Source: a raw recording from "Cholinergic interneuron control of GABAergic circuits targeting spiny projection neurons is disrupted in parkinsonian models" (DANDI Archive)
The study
The authors ask how striatal cholinergic interneurons, which release acetylcholine, act on GABAergic interneurons that regulate spiny projection neurons, comparing healthy mice with Parkinson's disease models.

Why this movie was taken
It is one of many repeated trials imaging electrically evoked acetylcholine release in control and model mice; it was not chosen for what it shows. This is a control (wild-type, male C57BL/6) mouse, mouse 2, slice 3, field 3, trial 1: striatum in a live 280 µm sagittal slice, two-photon imaging at 920 nm. GRAB-ACh3.0 is a membrane sensor that brightens when it binds extracellular acetylcholine. Left: lightly smoothed fluorescence, fixed contrast. Right: more heavily smoothed dF/F against the 3 s before the pulse, black -20% to white +150%. The field is a disc 50 µm across; the corners and central dot are unscanned. 146 frames, about 51 ms apart, 0 to 7.449 s. A single electrical pulse is logged at 4.95 s, from a bipolar electrode outside the field, leaving about 2.5 s afterwards. Three-frame smoothing blurs fast timing; fine flicker is photon noise; motion and bleaching are uncorrected. Any drug present in this trial is not stated. No structures are labelled.

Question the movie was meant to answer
Does the acetylcholine sensor signal change around a single electrical pulse, and if so when, where and for how long?

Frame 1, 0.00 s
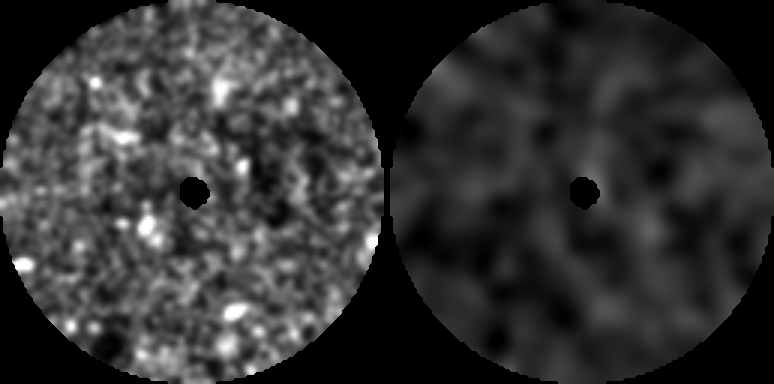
The striatal neuropil here is at rest, almost five seconds before the pulse. Cholinergic interneurons are only a percent or two of striatal neurons, but their axons branch so densely that even this 50 µm disc probably holds many release sites. In slices they commonly fire on their own at a few hertz (2-10 Hz without synaptic input, PMC6587740), releasing acetylcholine that acetylcholinesterase quickly breaks down. What escapes reaches muscarinic receptors on spiny projection neurons and on the cholinergic terminals themselves, where they restrain further release, and nicotinic receptors on dopamine axons and some GABAergic interneurons.

GRAB-ACh3.0, built on a muscarinic receptor, reports this extracellular acetylcholine at the membranes carrying it. Its signal forms a fine mesh, as expected of intermingled processes, with a few brighter spots that could be dense membrane or sensor aggregates rather than active terminals. Darker gaps may be cell bodies or axon bundles with little sensor. The field as a whole sits about 6% above the reference period used for dF/F, which could be sensor not yet bleached or a slightly higher acetylcholine tone. The mottling on top of it fits photon noise, so no local release can be singled out. The pulse will test how much acetylcholine these axons release together, and how fast it is cleared.

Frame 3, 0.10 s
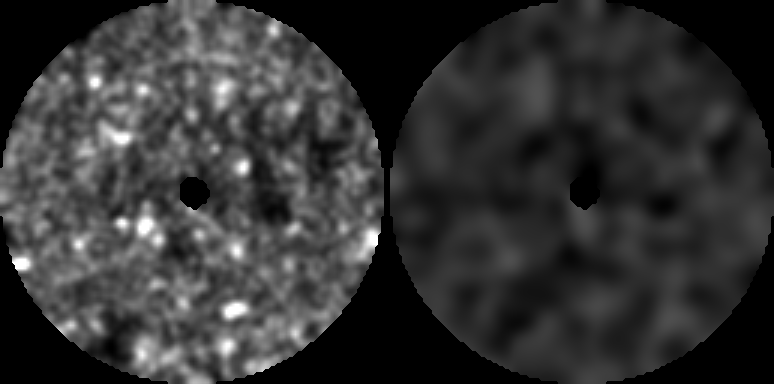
The cholinergic axons stay at rest, with no release the sensor can resolve in this tenth of a second. GRAB-ACh3.0 stays about 6 to 8% above its reference level across the neuropil as a whole, and its faint patches rearrange from one frame to the next instead of brightening and fading in place, as photon noise would. The brightest spots keep their positions and much of their intensity, which supports the earlier reading that they are sensor-rich membrane or aggregates rather than terminals caught releasing.

The silence says little about whether the interneurons are firing. At a few spikes per second, a window this short could easily fall between spikes. Even a spike in one axon might free too little acetylcholine, cleared too quickly by acetylcholinesterase, to rise above this noise. A single pulse differs because it can recruit many axons at once.

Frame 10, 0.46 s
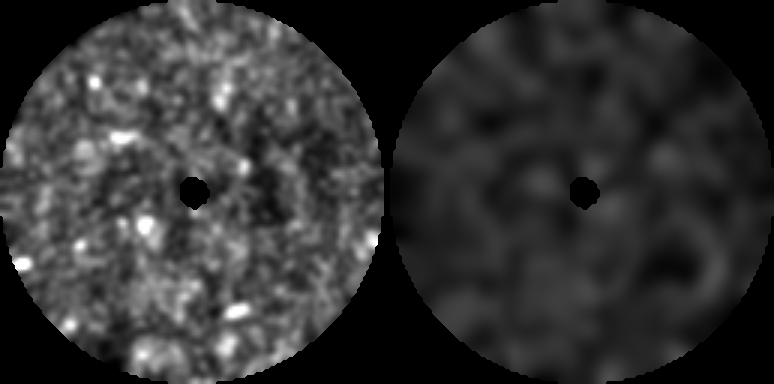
The cholinergic axons still show no resolvable release, although the stretch watched is now nearly half a second, long enough for a tonically active interneuron to fire once or more. GRAB-ACh3.0 patches appear and dissolve within two or three frames, about the span of the smoothing. In other single-pulse trials of this study the sensor signal takes about 0.2 s to halve after its peak, so real release should jump and then fade over several frames, which no patch does.

The field also never jumps as a whole, which argues against a large synchronous discharge of many axons. Scattered single-axon spikes could still pass unseen. The whole field does remain about 7% brighter than in the reference period, which begins later, at about 1.95 s. Bleaching of the sensor is the likeliest cause, because no correction was made for it, but a slow decline in acetylcholine tone would look the same.

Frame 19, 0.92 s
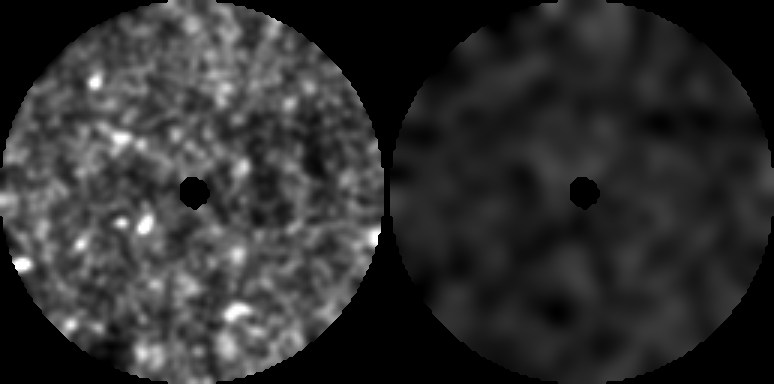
The cholinergic axons still give no resolvable release over this further half-second. The only shared change is slow: the neuropil as a whole dims from about 7% to 3% above the GRAB-ACh3.0 reference level, without a step, as bleaching would do, though a gentle fall in acetylcholine tone cannot be told apart from it. Local patches are weak and gone within a few frames. If the interneurons are firing, their spikes are probably scattered across cells, so that acetylcholinesterase keeps each small release below the noise or holds the summed release at a steady tone within the baseline.

The resting structure holds too. The bright spots keep their places, with only brief changes in intensity, as stable sensor-rich membrane or aggregates would. The darker area beside the centre also persists, so it is a lasting sensor-poor structure. It is several micrometres across, which would suit part of a cell body or an axon bundle, though nothing here identifies it.

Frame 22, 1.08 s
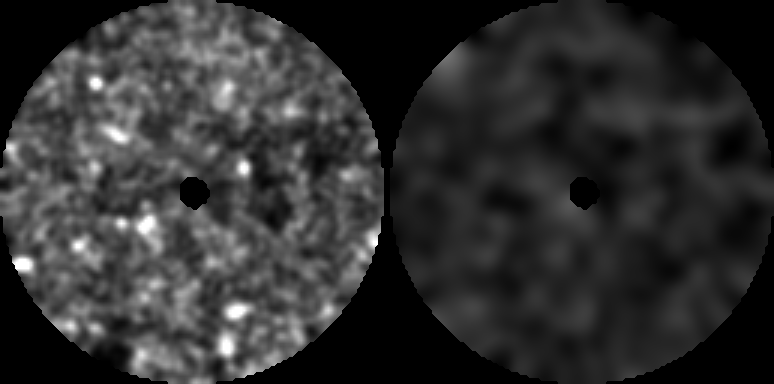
The cholinergic axons remain without resolvable release, and GRAB-ACh3.0 stays about 4% above its reference level across the neuropil. The one candidate is a patch at the rim of the field that brightens over the last two frames, to about 20%. A spike in a nearby axon could do this, but so could noise, which is larger at the edge because fewer pixels are averaged there. In other single-pulse trials of this study the signal takes about 0.2 s to halve after its peak, so release should make the patch rise sharply and fade more slowly over several frames. The shape of its decline is the test.

A small bright spot bordering the sensor-poor area stands out more than it did at 0.92 s, yet the dF/F around it shows no matching spread. Acetylcholine diffusing from a terminal would probably light a halo of neighbouring membrane, so photon noise or a slight focus change on a sensor-rich spot explains this better.

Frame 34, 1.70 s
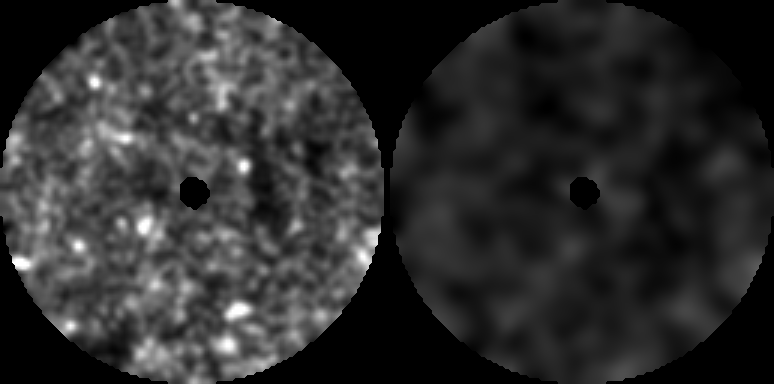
The cholinergic axons still give no resolvable release, and the one candidate from 1.08 s has failed its test. The patch at the rim falls as abruptly as it rose and is gone by 1.18 s. That symmetrical course is what the smoothing makes of one noisy frame, whereas released acetylcholine should leave GRAB-ACh3.0 fading over about 0.2 s or more, as in other single-pulse trials of this study. A very small release cannot be ruled out.

Elsewhere the weak patches keep changing place. The small spot bordering the sensor-poor area stays put and varies only modestly in brightness, again without a lasting halo, so it is probably stable sensor-rich membrane. The neuropil as a whole does dim, from about 4% above the reference level at 1.08 s to the reference level by 1.5 s, and is still there at 1.70 s. The earlier slow decline has thus continued. Bleaching probably accounts for most of it, but dF/F cannot separate that from a modest fall in acetylcholine tone.

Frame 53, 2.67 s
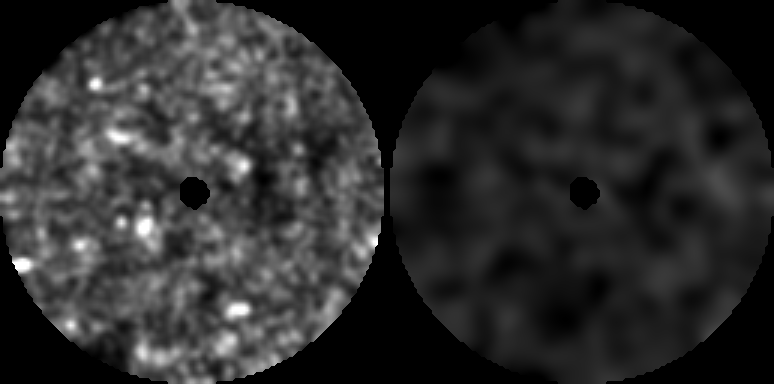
The cholinergic axons show no resolvable release over this further second, long enough for a tonically active interneuron to fire several times. Weak GRAB-ACh3.0 patches, including a faint one toward the rim now, are no stronger than the flicker elsewhere, and none of the earlier ones jumps and then fades in place. The bright spots and the sensor-poor area also keep their positions, so the tissue has not shifted enough to mimic or hide a sizeable response.

From about 1.95 s these frames belong to the dF/F reference period, so an average near zero is now partly built in and says less about acetylcholine tone. Within it the whole neuropil only drifts, from about 3% above reference at 1.95 s to zero by 2.67 s, slowly and without a step. That argues against a large synchronous discharge of the cholinergic network; bleaching is the simplest reason for the drift.

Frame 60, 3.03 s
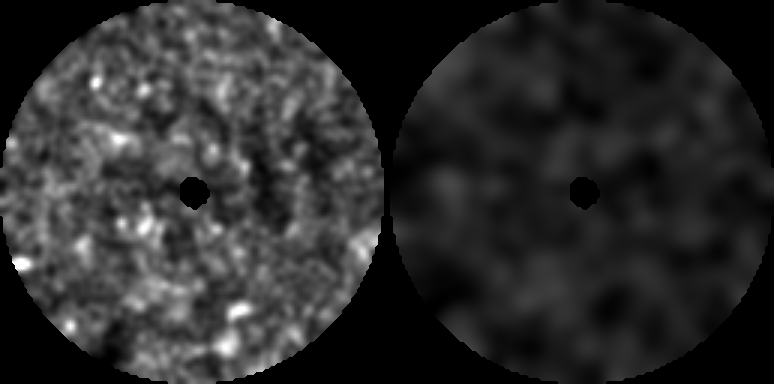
The cholinergic axons still give no release that can be told from noise. Two GRAB-ACh3.0 patches stand out slightly, one toward the rim at 2.77 s and one between the centre and the lower rim at 2.88 to 2.93 s. The first is gone by the next frame shown and the second has largely dissolved by 2.98 s, about the span of the smoothing and faster than the roughly 0.2 s the signal takes to halve after a pulse in other trials of this study. The average across the field lifts by less than 2% with the second patch and falls back at once, and nothing spreads from one to the other, so nothing suggests a shared discharge.

The sensor-poor area looks a little more sharply outlined by 3.03 s, while the small spot on its border and the bright cluster on the opposite side of the centre have dimmed. With no matching lasting fall in dF/F, photon noise or a slight focus change is likelier than a drop in acetylcholine. This flicker sets the floor that an evoked response must exceed.

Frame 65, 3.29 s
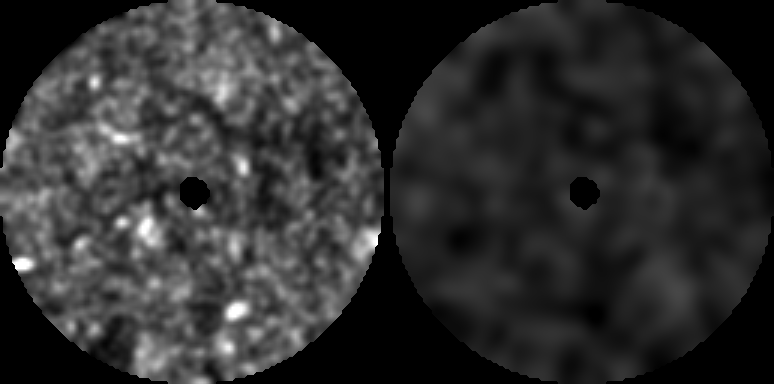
The cholinergic axons show no clear release about 1.7 s before the pulse, but the neuropil as a whole has just brightened slightly. A GRAB-ACh3.0 patch at the rim is strongest at 3.08 s and gone by 3.19 s, and a fainter one hugs the unscanned centre from about 3.13 to 3.24 s; both lie where fewer pixels are averaged, so noise is the likelier cause. Between 3.19 and 3.29 s, however, the average across the field rises by about 3%, most of it on one flank and in a broad weak patch between the centre and the lower rim. A loosely synchronised spontaneous discharge of a few axons could do this, as could noise, and its duration will be the test.

The small spot bordering the sensor-poor area, dim at 3.03 s, has recovered, and that area's outline has softened again. This quick reversal supports the earlier view that noise or slight focus change, not falling acetylcholine, caused the dimming.

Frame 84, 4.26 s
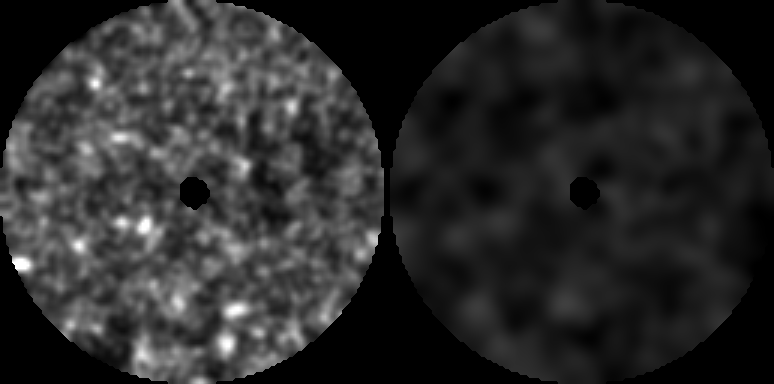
The cholinergic axons may have released a little acetylcholine spontaneously between 3.29 and 3.54 s, but the evidence is weak. The average GRAB-ACh3.0 signal stays about 3% above its neighbouring frames for about a quarter of a second, longer than the smoothing, with broad patches on opposite flanks of the field that gain about 10% or more. Against release, it holds as a plateau and drops abruptly by 3.60 s instead of decaying, and a dark bar beside the unscanned centre appears at the same time. Noise or brief instability therefore remains possible. A small patch against the centre at 3.60 s is gone by 3.80 s and lies where noise is greatest.

The spot bordering the sensor-poor area dims at 3.80 s, recovers by 3.96 s and is weaker again at 4.26 s, without a lasting dF/F change around it, so it still behaves like stable membrane seen through noise or slight focus change. From 3.60 s the neuropil only drifts down by about 2%, as bleaching would. Nothing here suggests a large network discharge that would leave the terminals depleted or held back by their muscarinic autoreceptors.

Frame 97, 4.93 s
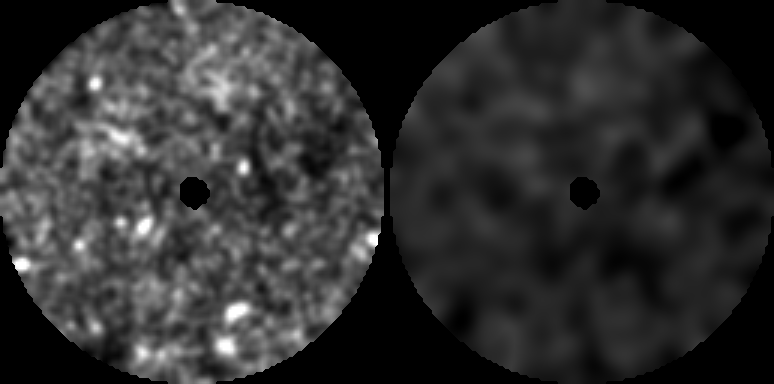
The cholinergic axons reach the pulse quietly and probably begin to release acetylcholine in this very frame. Through 4.83 s, GRAB-ACh3.0 patches appear and dissolve in changing places, and the darker dF/F patches around the sensor-poor area are just as short-lived. The bright spots hold their positions, so the tissue is steady enough for a rise to be read as acetylcholine rather than movement.

Between 4.83 and 4.93 s the average across the field rises by nearly 7%, about twice the largest change over two frames seen earlier in the trial, and the share of neuropil above its reference level goes from about a quarter to two thirds. The lift is broad and strongest on the side of the centre away from the sensor-poor area. This frame is labelled about 20 ms before the pulse, but it takes about 51 ms to scan and three-frame smoothing mixes in light collected after it. The lift therefore need not precede the pulse, and it is best read as the first trace of evoked release. If so, it should grow and outlast the smoothing.

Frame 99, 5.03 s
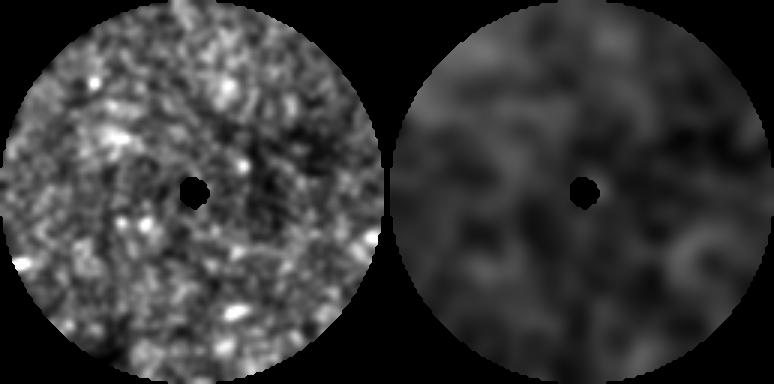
The cholinergic axons have released acetylcholine in response to the pulse. GRAB-ACh3.0 averaged over the whole field climbs to about 12% above its slow baseline at 4.98 s and 14% at 5.03 s, more than ten times the scatter of the resting signal and about five times its largest earlier excursion. Most of the neuropil takes part. The gain is greatest on the side away from the sensor-poor area, reaching about 35% near the rim and 20% in a band inward from it, and an arc on the opposite side gains about 20 to 25%, present at both times. The sensor-poor area itself hardly changes.

An electrical pulse can fire many axons directly, opening calcium channels that trigger vesicle fusion within milliseconds, so the climb over two or three frames mainly reflects sensor binding and the smoothing. The unevenness may come from terminal density, sensor expression, the number of axons recruited on each side, or noise. The bright spots keep their places, arguing against movement. The response is nonetheless small: other control fields of this study gain about 60 to 95% on average after one pulse.

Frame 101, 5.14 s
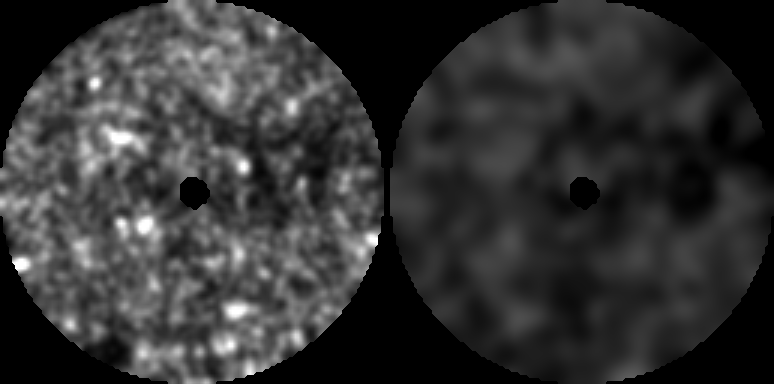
The cholinergic axons have stopped adding acetylcholine, and the evoked signal is falling from its peak. GRAB-ACh3.0 averaged over the field is still about 12% above its slow baseline at 5.09 s and 10% at 5.14 s, so roughly two thirds of the response remains almost 0.2 s after the pulse. It stays strongest in the same parts of the neuropil, on the side away from the sensor-poor area and, less strongly, around the opposite arc. Noise would not keep that pattern. A darker patch forms near the sensor-poor area, where dim baseline makes dF/F noisy.

A single early peak followed at once by decline fits one brief volley of release. Acetylcholinesterase and diffusion probably remove the transmitter faster than this, so the fall seen here partly reflects the sensor letting go. Muscarinic autoreceptors would restrain further release, but nothing here isolates their part. The small size of the response could come from few recruited axons, low release probability or an unstated drug that limits release or the sensor; these frames cannot separate them.

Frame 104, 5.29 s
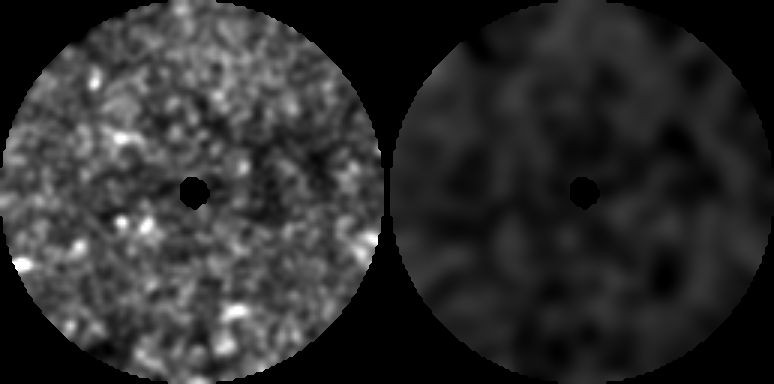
The neuropil is clearing the released acetylcholine, and the cholinergic axons show no renewed release. GRAB-ACh3.0 averaged over the field falls from about 8% above its slow baseline at 5.19 s to 5% at 5.24 s and 3% at 5.29 s. It passes half its peak about 0.2 s after that peak and now holds about a fifth of it, still mostly on the side away from the sensor-poor area. That time course resembles larger evoked signals in other control fields of this study, which supports real release on a smaller scale.

Clearance by acetylcholinesterase probably shapes much of this decay: in other striatal slices, a compound that inhibits the enzyme prolonged GRAB-ACh3.0 signals evoked by one pulse without enlarging their peak (PMC13449880). No second wave of firing tops the signal up. In other striatal recordings, stimulation can be followed by a pause in cholinergic interneuron firing, which might lower acetylcholine tone. The scattered dark dF/F patches at 5.24 and 5.29 s change position and do not form a shared dip, so they are not evidence of one.

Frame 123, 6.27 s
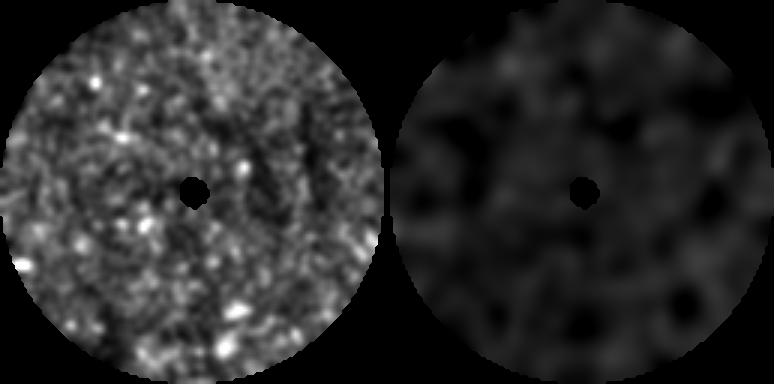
The cholinergic axons show no delayed release up to about 1.3 s after the pulse, and the evoked signal is over. GRAB-ACh3.0 averaged over the field decays to its slow baseline by about 5.45 s, half a second after the pulse. A patch at the rim is bright at 5.45 s and has largely gone by 5.60 s; it lies close to the strongest part of the response, so it could be a last remnant, but noise is also greatest there. A faint patch beside the unscanned centre fades as quickly. The freed transmitter has been cleared and the sensor has let go of it, leaving no lasting rise in acetylcholine.

In other striatal recordings, a pause in cholinergic firing can be followed by rebound spiking, but no shared dip or second rise marks either here. The field is about 3% below its reference level by 6.27 s, which continues the slow decline seen since the start and so points to bleaching rather than falling tone. The sensor-poor area looks sharper too, as it did briefly before the pulse, while the bright spots hold their places.

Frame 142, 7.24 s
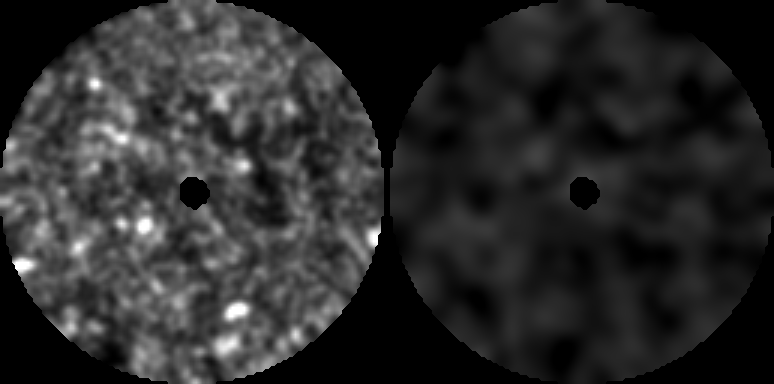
The cholinergic axons stay without resolvable release to about 2.3 s after the pulse, and the faint darkening at 6.27 s does not develop into a distinct fall in acetylcholine. The average GRAB-ACh3.0 signal wanders between about 2 and 4% below its reference level, on the slow downward trend that bleaching would give. Patches brighten and dim in changing places. A dark patch beside the unscanned centre at 6.94 s is gone by 7.09 s. Dark patches recur from 6.58 to 7.09 s around the sensor-poor area, but they shift in shape, and a dim baseline there exaggerates noise or slight focus change.

The bright spots keep their places, so movement is unlikely to have hidden a large late response. If the interneurons paused or rebounded, the change in tone was too small to see here. Over the trial so far, the one clear response is the single rise at the pulse, broad but modest, over within about half a second. Few recruited axons, low release probability and an unstated drug all remain possible reasons for its small size.

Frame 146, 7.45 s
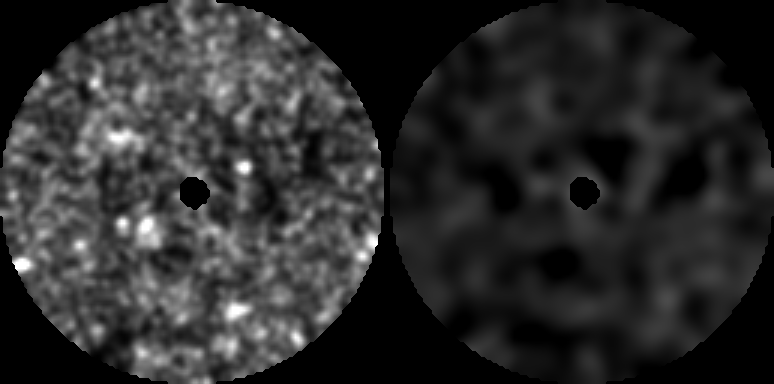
The cholinergic axons end the trial, about 2.5 s after the pulse, without any late release or fall in acetylcholine that stands clear of noise. GRAB-ACh3.0 dF/F becomes more uneven only at 7.40 and 7.45 s, with dark patches on both sides of the centre and a brighter strip beside the sensor-poor area. Brightening and darkening side by side do not fit a shared change in tone. The last frame probably has fewer neighbours to smooth with, which would exaggerate noise. The spot bordering the sensor-poor area brightens while another toward the rim dims, so slight focus change may contribute, and the recording stops before persistence can be tested.

The late neuropil therefore resembles its resting state, apart from the few per cent of slow dimming that bleaching probably explains. The acetylcholine freed by the pulse has been cleared, although dF/F cannot measure the tone that remains. The pulse response was small, but its whole-field rise and orderly decay show that these axons can release; one trial cannot say why they released so little.

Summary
Cholinergic interneurons spread dense axons through the striatum, and the acetylcholine they release is quickly broken down by acetylcholinesterase. GRAB-ACh3.0 reports what reaches sensor-bearing membranes in this small patch of neuropil. Before the pulse the axons gave no clear release. The whole field dimmed slowly, by about 7% from the first half-second to the reference period, which bleaching probably explains, and weak patches such as the one at 1.08 s came and went like smoothed noise. A rise of about 3% from 3.29 to 3.54 s is the only candidate for spontaneous release, and it is not secure. At the pulse the axons released acetylcholine: the signal began to lift in the 4.93 s frame, peaked at 5.03 s about 14% above its slow baseline, passed half its peak by about 5.2 s and was back at baseline by about 5.45 s. Until 7.45 s no delayed release, pause or rebound could be resolved. The bright spots and sensor-poor areas kept their places, so movement explains neither the response nor its end.

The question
Yes: the signal changes around the pulse. The evoked peak is more than ten times the scatter of the resting field average and about five times its largest earlier excursion. Most of the neuropil rises, most strongly on the side away from the main sensor-poor area (about 20%, up to 35% near the rim), with a second patch of 20 to 25% on the opposite side; the main sensor-poor area barely changes. Onset falls within about one frame of the pulse, and smoothing prevents finer timing or any claim that it came first. The fall has a time constant of about 0.16 s, close to that in other control trials of this study. The response is unusually small: three other control trials, one from the same mouse, reached about 60 to 95%. Few recruited axons, low release probability or an unstated drug could each explain this. The local pattern comes from one noisy trial, so averaging repeated trials would be needed to trust individual sites.

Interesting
First, the response is several times smaller than in other control fields but has nearly the same time course. That suggests less acetylcholine or fewer active axons rather than altered clearance; my confidence is moderate. Moving the electrode, raising the stimulus and puffing acetylcholine onto the same field would separate weak recruitment from weak sensor.

Second, spontaneous release was at most marginal in nearly 5 s, although these interneurons commonly fire in slices. Another control trial shows a clear brightening over part of the field about 0.3 s before its pulse, so such events can be seen with this method. The 3.29 to 3.54 s rise here is long enough to be interesting, but its flat top and abrupt end argue against release. Cell-attached recording during imaging, then tetrodotoxin, would test it.

Third, sensor-poor areas persist beside the centre and at the lower rim, and the larger one shows little evoked change. They could be cell bodies, axon bundles or vessels; I am confident that they last, not what they are. Several compact bright spots also hold position. The brightest are clipped by the display and the others vary too much to judge, so whether they respond to acetylcholine is open; they could be dense sensor membrane, intracellular sensor or autofluorescent material. A z-stack with soma, myelin and vessel labels, and a muscarinic antagonist that blocks the sensor, would help identify both.

